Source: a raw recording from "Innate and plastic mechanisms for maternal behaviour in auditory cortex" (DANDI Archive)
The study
Virgin female mice can learn to retrieve isolated pups while co-housed with a mother and litter. The authors imaged calcium in excitatory or inhibitory auditory cortex neurons while playing pure tones, pup calls or tempo-morphed calls, to ask how much cortical sensitivity to pup calls is innate and how experience with pups and oxytocin shape it.

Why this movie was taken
It is one of many raw recordings made at stages before and after retrieval began, not chosen for what it shows; it may be uneventful. NV43 (C57BL/6), initially naive, was co-housed, tested for retrieval every 12 h, and imaged here after she had begun to retrieve; the exact interval is not given. In vivo two-photon imaging of a calcium indicator (type not recorded) in excitatory neurons; a cell brightens as calcium rises with firing. Pure tones in half-octave steps were played, but sound times are not stored, so brightening cannot be tied to a particular tone. One grey panel, 232 frames, about 0.26 s apart, 59.14 s, cut from the middle of a longer recording (raw frames 693-926 of 1450). Three-frame running mean (0.8 s) and slight spatial smoothing blur fast events; fixed contrast; no motion or bleaching correction, so the picture may shift. Scale not recorded; may be rotated or mirrored.

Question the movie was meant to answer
Which excitatory neurons, if any, change in brightness during the tone session, when, and for how long?

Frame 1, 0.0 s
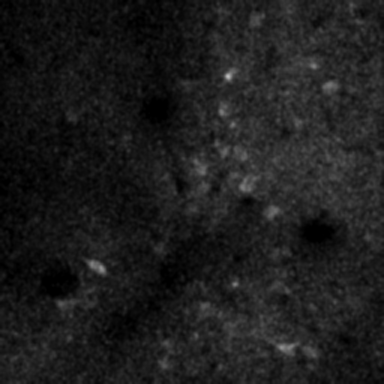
Excitatory neurons of the auditory cortex lie here among blood vessels and a mesh of dendrites and axons (neuropil), in a mouse that has begun retrieving pups. When such a neuron fires, calcium enters through voltage-gated channels and binds the indicator. Pumps and buffers then clear it, so a short burst typically gives a fast rise and a decay lasting from a few tenths of a second to seconds. In other auditory cortex recordings, tone responses are sparse and cells differ in preferred frequency; tone tuning offers a reference for judging how selectively the cortex treats pup calls. Without sound times, the movie can show which cells fire but not what drove them.

At this moment the population looks mostly quiet, with perhaps twenty cell bodies standing only slightly above a diffuse neuropil glow. Some, such as the one near the centre, have a brighter rim and darker middle, as expected when the indicator stays out of the nucleus. The round black gaps are probably vessels, and the dim diagonal band is probably the shadow of a surface vessel. A compact spot in the upper cluster, a spindle-shaped cell beside one vessel and a triangular cell low in the field are brightest. One frame cannot separate firing from high indicator expression or resting calcium.

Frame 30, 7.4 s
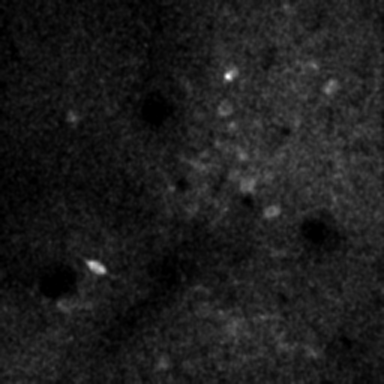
A few neurons fire while most of the population stays near baseline, so activity here is sparse and staggered. By 1.3 s, thin, straight processes low in the field have lit up with nearby spots. They stay bright to 3.6 s and largely fade by 6.1 s. They are probably dendrites carrying calcium from back-propagating or local dendritic spikes, perhaps branches of one neuron.

The compact spot in the upper cluster flares between 1.3 and 2.6 s, stays intense through 4.9 s, then falls most of the way back by 7.4 s. That plateau suggests repeated spiking or slow clearance rather than one brief burst; it abuts a dimmer body, so it may be a dendrite in cross-section. An isolated cell beyond the upper vessel brightens from 1.3 to 3.6 s, and a central cell briefly around 2.6 s. The spindle-shaped cell fluctuates, then is brightest at 7.4 s, probably a new burst.

The triangular cell has almost vanished by 7.4 s; calcium decay or a slight focus shift could explain it.

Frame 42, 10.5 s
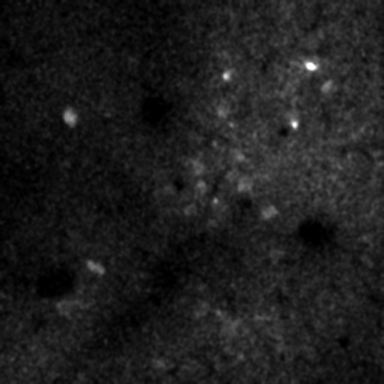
A new set of neurons or dendrites fires nearly together at the end of this interval, while the earlier active cells wind down separately. In the upper cluster one compact structure, distinct from the spot that flared in the first seconds, begins to brighten by 10.0 s and is intense at 10.5 s, when a second appears beside a small vessel. A fainter spot and a cell body near the centre also rise. Near-coincidence suggests shared input, perhaps a tone or a spontaneous network event, but sound times are missing and averaging blurs the order. The picture shifts slightly, yet neighbouring cell bodies barely change, so motion alone is unlikely to explain the two strong signals. Both are smaller than the ringed bodies, so they may be dendrites or the edges of somata.

The isolated cell beyond the upper vessel fires again, rising from 7.9 to 8.7 s and staying raised through 10.5 s, probably from continued spiking or slow clearance. The spindle-shaped cell climbs further to a peak at 8.4 s, then fades over about two seconds, consistent with calcium clearance after its burst.

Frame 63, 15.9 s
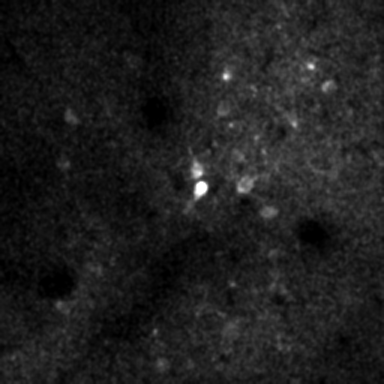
A tight central group of neurons becomes active late in this interval, and one of them fires strongly. It is near baseline at 14.1 s, has a bright rim by 14.8 s and saturates the display by 15.9 s. A climb lasting more than a second suggests a train of spikes adding calcium faster than pumps remove it. The filled-in nucleus is probably display saturation and out-of-focus light, not calcium indicator entering it. The cell touching it rises by 15.9 s, with a thin process, probably a dendrite, now visible, and a ringed cell near a small vessel rises more weakly. Shared input or local excitation could recruit them in this order, but light spilling from the brightest cell may add to its neighbour's signal.

The two compact structures that rose together now diverge: one decays from 11.3 s, while the one beside the small vessel dips, rises again at 13.3 s and fades by 15.9 s. Their earlier coincidence therefore did not become lasting synchrony. The upper-cluster spot that flared in the first seconds brightens twice more, around 12.5-13 s and at 14.6 s, so it was not finished firing. Two dim bodies near the upper vessel light briefly at 12.5-13.1 s. The isolated cell and the spindle-shaped cell return toward baseline.

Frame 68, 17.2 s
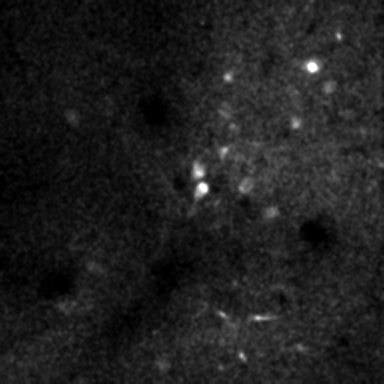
Dendrites low in the field and a compact structure in the upper cluster light up together, though a shift in focal depth may contribute. The compact structure is the one that first rose at 10.5 s; it climbs again from about 16.4 s until it saturates the display, while the thin processes emerge at 16.4 s and stay bright through 17.2 s. Dendritic spikes and a burst of firing could produce this. The same dendrites were bright at 1.3 s, but then beside a different upper-cluster spot, which now keeps dimming. The dendrites recur; the pairing does not.

However, between 16.4 and 16.6 s the ringed cell near the small vessel loses its crisp rim, fine neuropil spots vanish and a wedge-shaped structure becomes a rounder body. Such simultaneous changes suggest tissue moving in depth, so the 1.3 s episode may also be partly a focus effect.

The strongly active central neuron dims only slightly and its neighbour stays bright, consistent with slow calcium clearance or continued spiking. A small cell just beyond them brightens from 16.9 s, possibly a later recruit.

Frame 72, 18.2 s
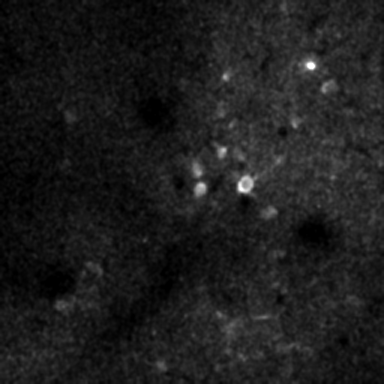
The ringed neuron beside the small vessel fires abruptly, with a burst of spikes the likely cause. It stays dim through 17.9 s, then its cytoplasm brightens steeply by 18.2 s around a nucleus that remains darker. A faint process running from the cell toward a small bright spot appears at the same time, probably its dendrite filling with calcium from back-propagating spikes. Refocusing cannot explain the jump, because its rim was already sharp at 17.7 s and nearby cells hold steady or dim.

The central pair fades gradually as this cell rises, consistent with calcium clearance after their earlier burst, so the group is recruited in sequence rather than together. The compact upper structure remains saturated but shrinks slightly.

The low dendrites fade from 17.4 s while rims sharpen in the ringed cell and the body beside the compact structure. A return toward the earlier depth would do this, strengthening the focus explanation for the dendrites' appearance, though calcium decay may contribute.

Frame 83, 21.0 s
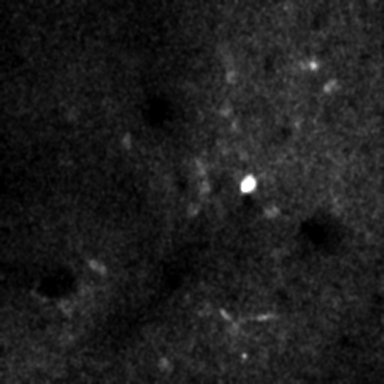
The ringed neuron's burst builds into the strongest response so far. Its soma saturates the display by 18.4 s and remains saturated at 21.0 s, so its true peak and early decay are hidden. Calcium also fills a long dendrite and a short process on the opposite side, as expected if spikes back-propagate. The dendrite falls to half its peak in about a second and is lost by 20.5 s. Thin branches can clear calcium faster because they have more membrane per volume (PMC2034355 shows this for dendritic spines), but nearby cells blur around 20.5 s, so tissue probably moved in depth too.

The low dendrites and a spot beneath them brighten from 18.7 s, peak around 19.2-19.5 s, then fade. Cell rims elsewhere stay sharp as they rise, so real dendritic calcium entry now looks likelier than the earlier focus explanation. Over the same second the central pair brightens again, peaking about 19.5 s, and a small cell beside the upper vessel, dim until now, rises from 18.9 to 19.7 s with a short tail, probably a dendrite. Shared input to these scattered elements is possible. The spindle-shaped cell, beside the other vessel, stays near baseline, with only a faint rise at 20.7-21.0 s. The compact upper structure declines gradually; the pair's late loss may be partly focus.

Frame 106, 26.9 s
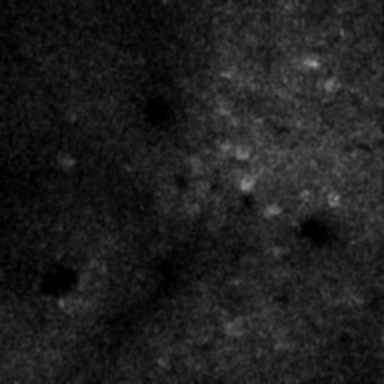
The ringed neuron beside the small vessel comes down from its burst while the compact upper structure is activated again. The neuron's soma leaves saturation by about 22.0 s and falls steadily. By 24.1-24.8 s its rim again surrounds a slightly darker nucleus, as expected when firing stops or slows and pumps clear cytoplasmic calcium. This supports the earlier view that the filled-in nucleus came largely from display saturation. The low dendrites lose most of their signal by 22.0-23.0 s, well before the soma.

The compact structure is still fading at 22.0 s, then jumps to saturation by 23.0 s and shrinks slowly through 25.9 s. Neighbouring cells change little, so a new burst or dendritic spike is likely. Its repeated episodes suggest recurring drive, though whether tones supply it is unknown.

At 26.9 s this structure smears and drops, the ringed neuron becomes wedge-shaped, and ringed cells appear near the large vessel. Tissue movement, probably partly in depth, explains this combination better than coordinated firing.

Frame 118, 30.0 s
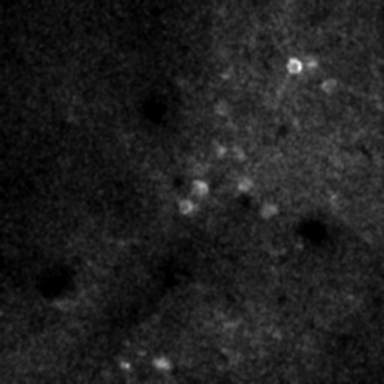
Excitatory neurons fire in sequence here, ending with three cells in two separate groups rising nearly together. The small central cell that brightened at 16.9 s jumps to saturation by 27.4 s while the cell beside it stays dim, then falls over about two seconds, as expected when pumps clear calcium after a short spike burst. Its onset falls within the tissue movement, but its strength and its earlier episode favour firing. A low cell follows, appearing at 27.9 s and saturating by 28.4 s. A thin beaded process near it emerges by 28.9-29.4 s and is lost by 30.0 s; it may be a spiny dendrite or an axon with varicosities, not necessarily that cell's own.

At 30.0 s a ringed neuron beside the compact upper structure fires abruptly, with a faint process, probably its dendrite, leaving the soma. Two central somata brighten too, one already faintly rising at 29.4 s: the cell that led the central group at 15.9 s and another just beyond it. Shared input could recruit them. Steady neighbours argue against focus alone, though slight movement may contribute to the compact structure's dimming. Its opposite change suggests it belongs to a different neuron.

The ringed cells near the large vessel fade by 27.9 s as other rims sharpen, supporting the earlier movement reading.

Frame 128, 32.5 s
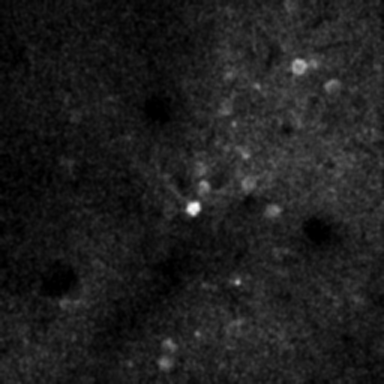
One of the two central somata that rose at 30.0 s fires twice here, and its second burst is far stronger. This is the cell farther from the upper cluster: it peaks modestly at 30.5 s, falls back through 31.2-32.0 s, then begins to saturate the display at 32.5 s. A faint process, probably a dendrite filling with calcium from back-propagating spikes, now leads away from it. Its partner, the cell that led the group at 15.9 s, drifts down, so this burst does not visibly recruit it.

The ringed neuron beside the compact upper structure peaks around 30.2-30.5 s, stays high to 31.5 s, then declines. Its process is lost by about 31.2 s, while the soma remains bright and regains a clearer rim by 32.5 s, consistent with slower somatic clearance.

From 31.2 to 31.7 s, the partner narrows, a second low cell body emerges and a small spot appears beyond the central group, so tissue probably moved in depth. The compact structure's brief rise at 31.7-32.0 s is therefore ambiguous. The central burst is more secure, because most neighbours hold steady or dim from 32.0 to 32.5 s.

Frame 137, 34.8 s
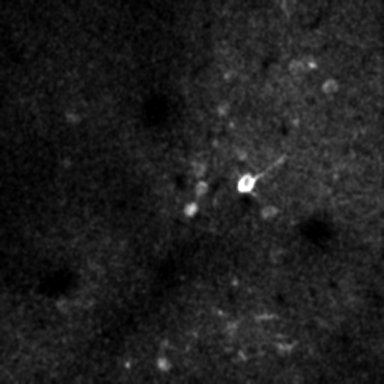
The ringed neuron beside the small vessel fires a second strong burst, about 16 s after its first. Its soma is still dim at 34.3 s, but by 34.8 s its cytoplasm saturates around a darker nucleus. The same long dendrite and short opposite process fill with calcium, consistent with spikes back-propagating into both. Steady neighbours rule out focus as the main cause.

Low dendrites brighten again, faintly from about 34.1 s and clearly by 34.8 s, though less than before. They also lit up during this neuron's first burst, so the two may share recurring input, but they were bright in the first seconds too, when this neuron was quiet. The dendrites seem to lead slightly this time, though tissue movement in depth could contribute: around 33.3-33.8 s a faint low soma is lost as a nearby spot appears. Over the same half second the low soma that fired at 28.4 s brightens modestly, from either a small burst or refocusing.

The central neuron peaks near 32.8 s, loses its process by 33.3 s and then dims slowly, again showing faster dendritic than somatic decline. The ringed neuron beside the compact upper structure approaches baseline, while that structure brightens modestly from 33.3 s, either from weak activity or refocusing.

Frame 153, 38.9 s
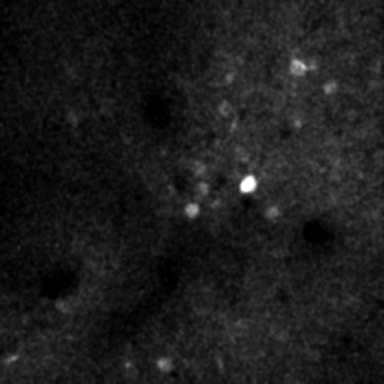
The ringed neuron beside the small vessel keeps a high calcium load after its second burst, while activity passes to other cells. By 35.1 s its soma is wholly saturated; the long dendrite then extends farther and another process appears, as expected if continued spikes invade several branches. The branches shrink to stubs by 36.9 s, but the soma stays saturated through 38.9 s, repeating the fast dendritic, slow somatic decline. Saturation hides whether firing continues. The low dendrites fade by about 36.1 s.

The central partner that stayed dim at 32.5 s now fires: it saturates briefly at 36.1-36.6 s, with a weaker rise in the cell touching it, then decays over two to three seconds. These same two cells rose together at 15.9 s and again at 19.5 s, which suggests shared drive, though spilled light may add to the weaker one. The third cell, which fired at 32.5 s, only declines, so adjoining cells can fire separately. A small spot beside the group also flashes at 36.1-36.9 s, perhaps a dendrite.

At 38.9 s the ringed body touching the compact upper structure brightens sharply, probably a new burst. The third central cell rises again too, but a process appearing elsewhere and changed outlines suggest tissue movement may contribute.

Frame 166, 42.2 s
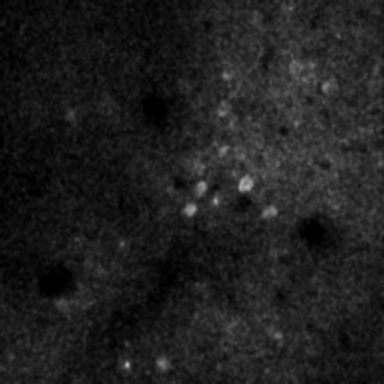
The population mostly unwinds over this interval as calcium is cleared, with little new strong firing. The ringed neuron beside the small vessel begins to leave saturation around 39.9 s and falls steadily, until its rim again surrounds a darker nucleus at 42.2 s. It stayed saturated for about 5 s, against roughly 3.5 s after its first burst, which suggests more spikes or longer firing this time.

The two cells rising at 38.9 s continue to 39.4 s, when the previously active central cell saturates and the ringed body by the compact structure shows a crisp, bright rim. That makes real firing likelier than movement. The ringed body then fades almost to baseline by 42.2 s, while the central cell drops by 40.5 s and stays moderately raised, perhaps because of further spiking or slower clearance.

A low spot strengthens from 39.9 s, possibly a dendrite. The soma-like patch visible low in the field at 40.5 s and the small spots near the central group at 42.2 s could reflect tissue moving in depth.

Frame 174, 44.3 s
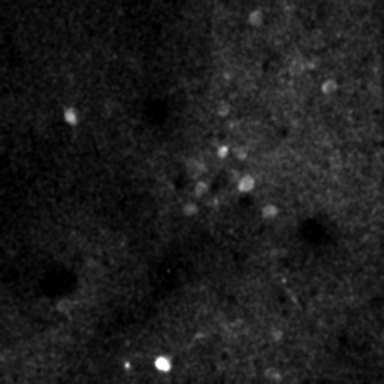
Two widely separated neurons fire nearly together here, shortly after the small central cell that fired at 27.4 s is activated again. That cell begins to brighten by 42.2 s, saturates by 43.3-43.5 s and then dims, a burst of firing in the same soma as before. Cell rims blur around 42.8-43.3 s, so tissue movement may shape its peak, but its rise begins while those rims are still sharp. The small spot beside the central group also flashes at 42.5 s.

The isolated cell beyond the upper vessel and the low soma that fired at 28.4 s then jump between 43.5 and 44.0 s; the low soma saturates. Their abruptness and the restored rims elsewhere favour spike bursts over refocusing. Their distance makes shared input likelier than light spill, though chance coincidence remains possible. A thin beaded process, dendrite or axon, also appears at 44.0 s, without a visible link to either soma.

The neighbouring central somata decline towards baseline, and the ringed neuron beside the small vessel stays moderately raised, consistent with slow clearance. A cell at the field's upper edge emerges around the blurring, so its rise is ambiguous.

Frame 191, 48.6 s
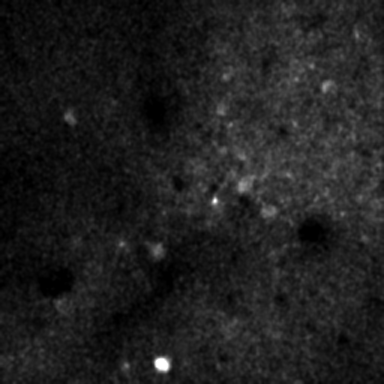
The low soma holds a heavy calcium load while most cells that fired earlier recover. It stays saturated throughout, now more than 4 s after its rise, and its bright area grows again at 46.1-47.1 s, so it probably kept firing rather than clearing one burst. The isolated cell that rose with it loses about two-thirds of its signal by 45.8 s and then rises only slightly at 47.9 s, suggesting fewer spikes or faster clearance: their shared onset did not produce matched responses. The small central cell fades steadily and is nearly lost by 47.1 s, with no new burst. The compact upper structure stays quiet.

The small spot beside the central group that flashed at 36.6 and 42.5 s reappears by 46.6 s, peaks near 47.1 s, dips at 47.9 s and brightens again by 48.6 s, perhaps dendritic calcium entry. A soma by the dark diagonal band and a nearby spot emerge with it, however, while the upper-edge cell fades, so tissue movement in depth may contribute. By 48.6 s the neuropil glows more strongly as the central somata are lost; diffuse axonal and dendritic activity could add to this, but focus change is at least as likely.

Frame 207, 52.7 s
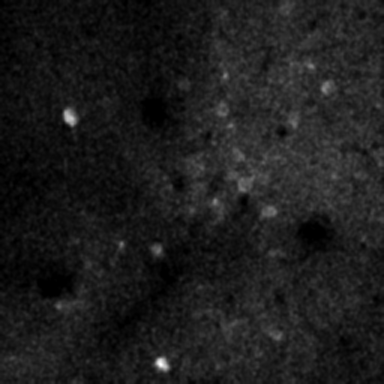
The isolated cell beyond the upper vessel fires again as the low soma finally recovers. The isolated cell decays almost to baseline by 49.9 s, starts rising by 52.0 s and is bright by 52.7 s. A faint process below it, probably a dendrite carrying calcium from back-propagating spikes, makes a genuine burst likelier than refocusing. The low soma shows at most a slight rise with it this time, so their joint onset at 44 s need not reflect reliable shared drive.

The low soma stays largely saturated to about 50 s, the longest such episode yet, then shrinks and dims as clearance outpaces calcium entry, until its fall stalls from 51.7 s, perhaps with a few further spikes.

Another low neuron, probably the patch glimpsed at 40.5 s, appears by 49.9 s, peaks at 50.4-50.7 s and is nearly lost by 52.7 s. Steady cells nearby favour a short burst, although small spots that flicker on at 50.7 s, perhaps dendrite or axon, leave room for some depth movement. The small central spot fades gradually without a new peak, consistent with slow clearance.

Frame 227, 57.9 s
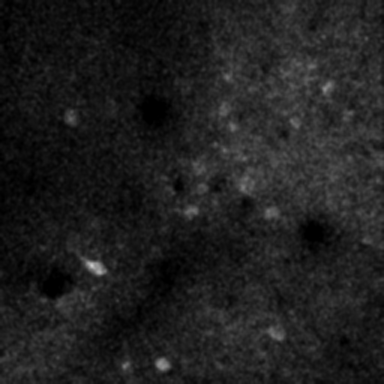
Two neurons fire in turn here while the earlier active cells recover. The low neuron that fired at about 50.5 s fires again about five seconds later: faint at 54.5 s, it saturates by 55.0-55.3 s, probably from a stronger spike burst. Its signal is already shrinking by 56.1 s and is close to baseline with a visible rim by 57.9 s, so clearance takes about two to three seconds. A short thin process, probably its own dendrite, leaves the soma at 55.3-55.6 s. Beaded fragments, dendrite or axon, light up farther away at 55.3 s and largely fade by 56.1 s, without a clear link to it.

At 57.9 s the spindle-shaped cell beside the low vessel becomes bright, having been dark at 57.1 s and nearly silent since its early bursts. A tapering process, probably its proximal dendrite, is bright too, which favours spiking that invades the branch over refocusing.

The isolated cell drops quickly from its burst, with a small second rise at 56.3 s, whereas the long-active low soma edges up to 53.8 s and then declines slowly, consistent with a heavier calcium load or a few more spikes. The soma by the diagonal band fades by 54.5 s and faint central bodies emerge from 55.3 s; tissue movement in depth may explain both.

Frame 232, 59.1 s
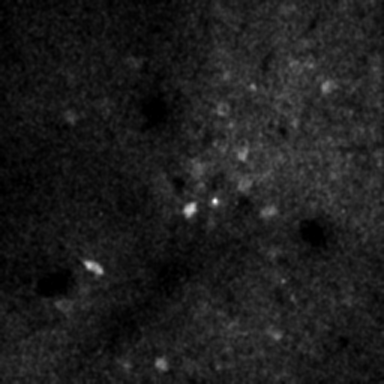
The third central neuron fires just after the spindle-shaped cell beside the low vessel, so the movie ends with activity still passing between separate cells. This soma, which also fired at 32.5 and 39.4 s, is already slightly raised at 57.9 s, climbs by 58.1 s and saturates from 58.4 s, probably from a spike train, then dims a little by 59.1 s. The small spot beside the group, active at 47-49 s, reappears at 58.4 s and keeps strengthening to the end; its small size and later rise suggest a dendrite or other process, with no visible link to that soma.

The spindle-shaped cell peaks around 58.1-58.4 s. Its tapering process is largely lost by 58.9 s while the soma stays bright, again consistent with faster dendritic clearance.

In the upper cluster, the ringed neuron that fired at 30.0 s reappears faintly and fades as other outlines change, so tissue movement in depth is likelier than firing there. The isolated cell returns close to baseline. Over the minute, firing was sparse and recurrent, but its link to tones remains unknown.

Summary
Excitatory neurons in auditory cortex fired sparsely, in separate bursts: of fifteen strongly active structures, usually two and never more than four were above half their peak at once. Spikes admit calcium quickly and pumps clear it slowly, so somata mostly rose within about a second and, when not heavily saturated, halved in one to two and a half. The ringed neuron beside the small vessel fired at 18.2 and 34.8 s, with calcium also filling its processes. Of three adjoining central cells, two rose together at 15.9, 19.5 and 36.1 s; the third rose at 30.0 s with one of them, then fired without either at 32.5, 39.4 and 58.4 s. A small cell nearby fired at 17.4, 27.4 and 43.5 s. In the upper cluster, one compact spot was bright from 1.5 to 6 s with later rises near 13 and 14.6 s, another rose at 10.5, 16.6 and 22.3 s, and the ringed cell touching the second fired at 30.0 and 38.9 s. The isolated cell and a low soma rose together by 44.0 s. A second low neuron fired at 50.4 and 55.3 s, and the spindle-shaped cell, bright early, fired again at 57.9 s.

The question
The movie answers this partly. Several excitatory neurons clearly brightened, most of them more than once. The ringed neuron was saturated from 18.4 to 22.0 s and from 34.8 to 39.7 s. The third central cell saturated at 32.5-33.5 s and briefly at 39.4 and 58.5 s. The low soma, after a short burst at 28.4 s, was saturated from 44.0 to about 50 s, while the isolated cell, bright at 44.0-44.3 s, had lost two-thirds of its signal by 45.8 s. Different sets were active at different times. Saturation hides peaks, averaging blurs onsets, and depth movement leaves several thin processes and faint cells uncertain. Onsets showed no reliable repeating period that might betray the tone schedule, so nothing here identifies tone responses, tuning or effects of pup experience.

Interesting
1. Some bursts came near tissue movement (26.4-27.6, 42.8-43.3, 57.9 s), but across the movie movement did not reliably precede firing. In two other recordings, one from this mouse, displacement was somewhat larger around onsets. Brief twitches alter auditory cortex activity, and pure tones can trigger them (PMC13326863), so movement, sound and focus change could be confused. Test with body video, pupil tracking and sound times.

2. Two touching central cells rose together three times, while the third mostly fired without them; the isolated and low cells shared an onset at 44 s but not their other strong onsets. Neighbours in auditory cortex often differ in tuning (PMC7269667), and repeats of one sound recruit different ensembles (PMC12685297), so either could apply. Onset clustering across the field was only borderline. Test with motion-corrected traces across repeated tones and silence.

3. The ringed neuron's dendrite halved within about a second while its soma stayed saturated for 3.6 and 5 s. Faster dendritic clearance is likely, but clipping exaggerates the gap. Low dendrites brightened near both its bursts and also at 1-4 s without it, so shared input is only possible. Test with unsaturated exposure, faster volumetric imaging and sparse labelling.

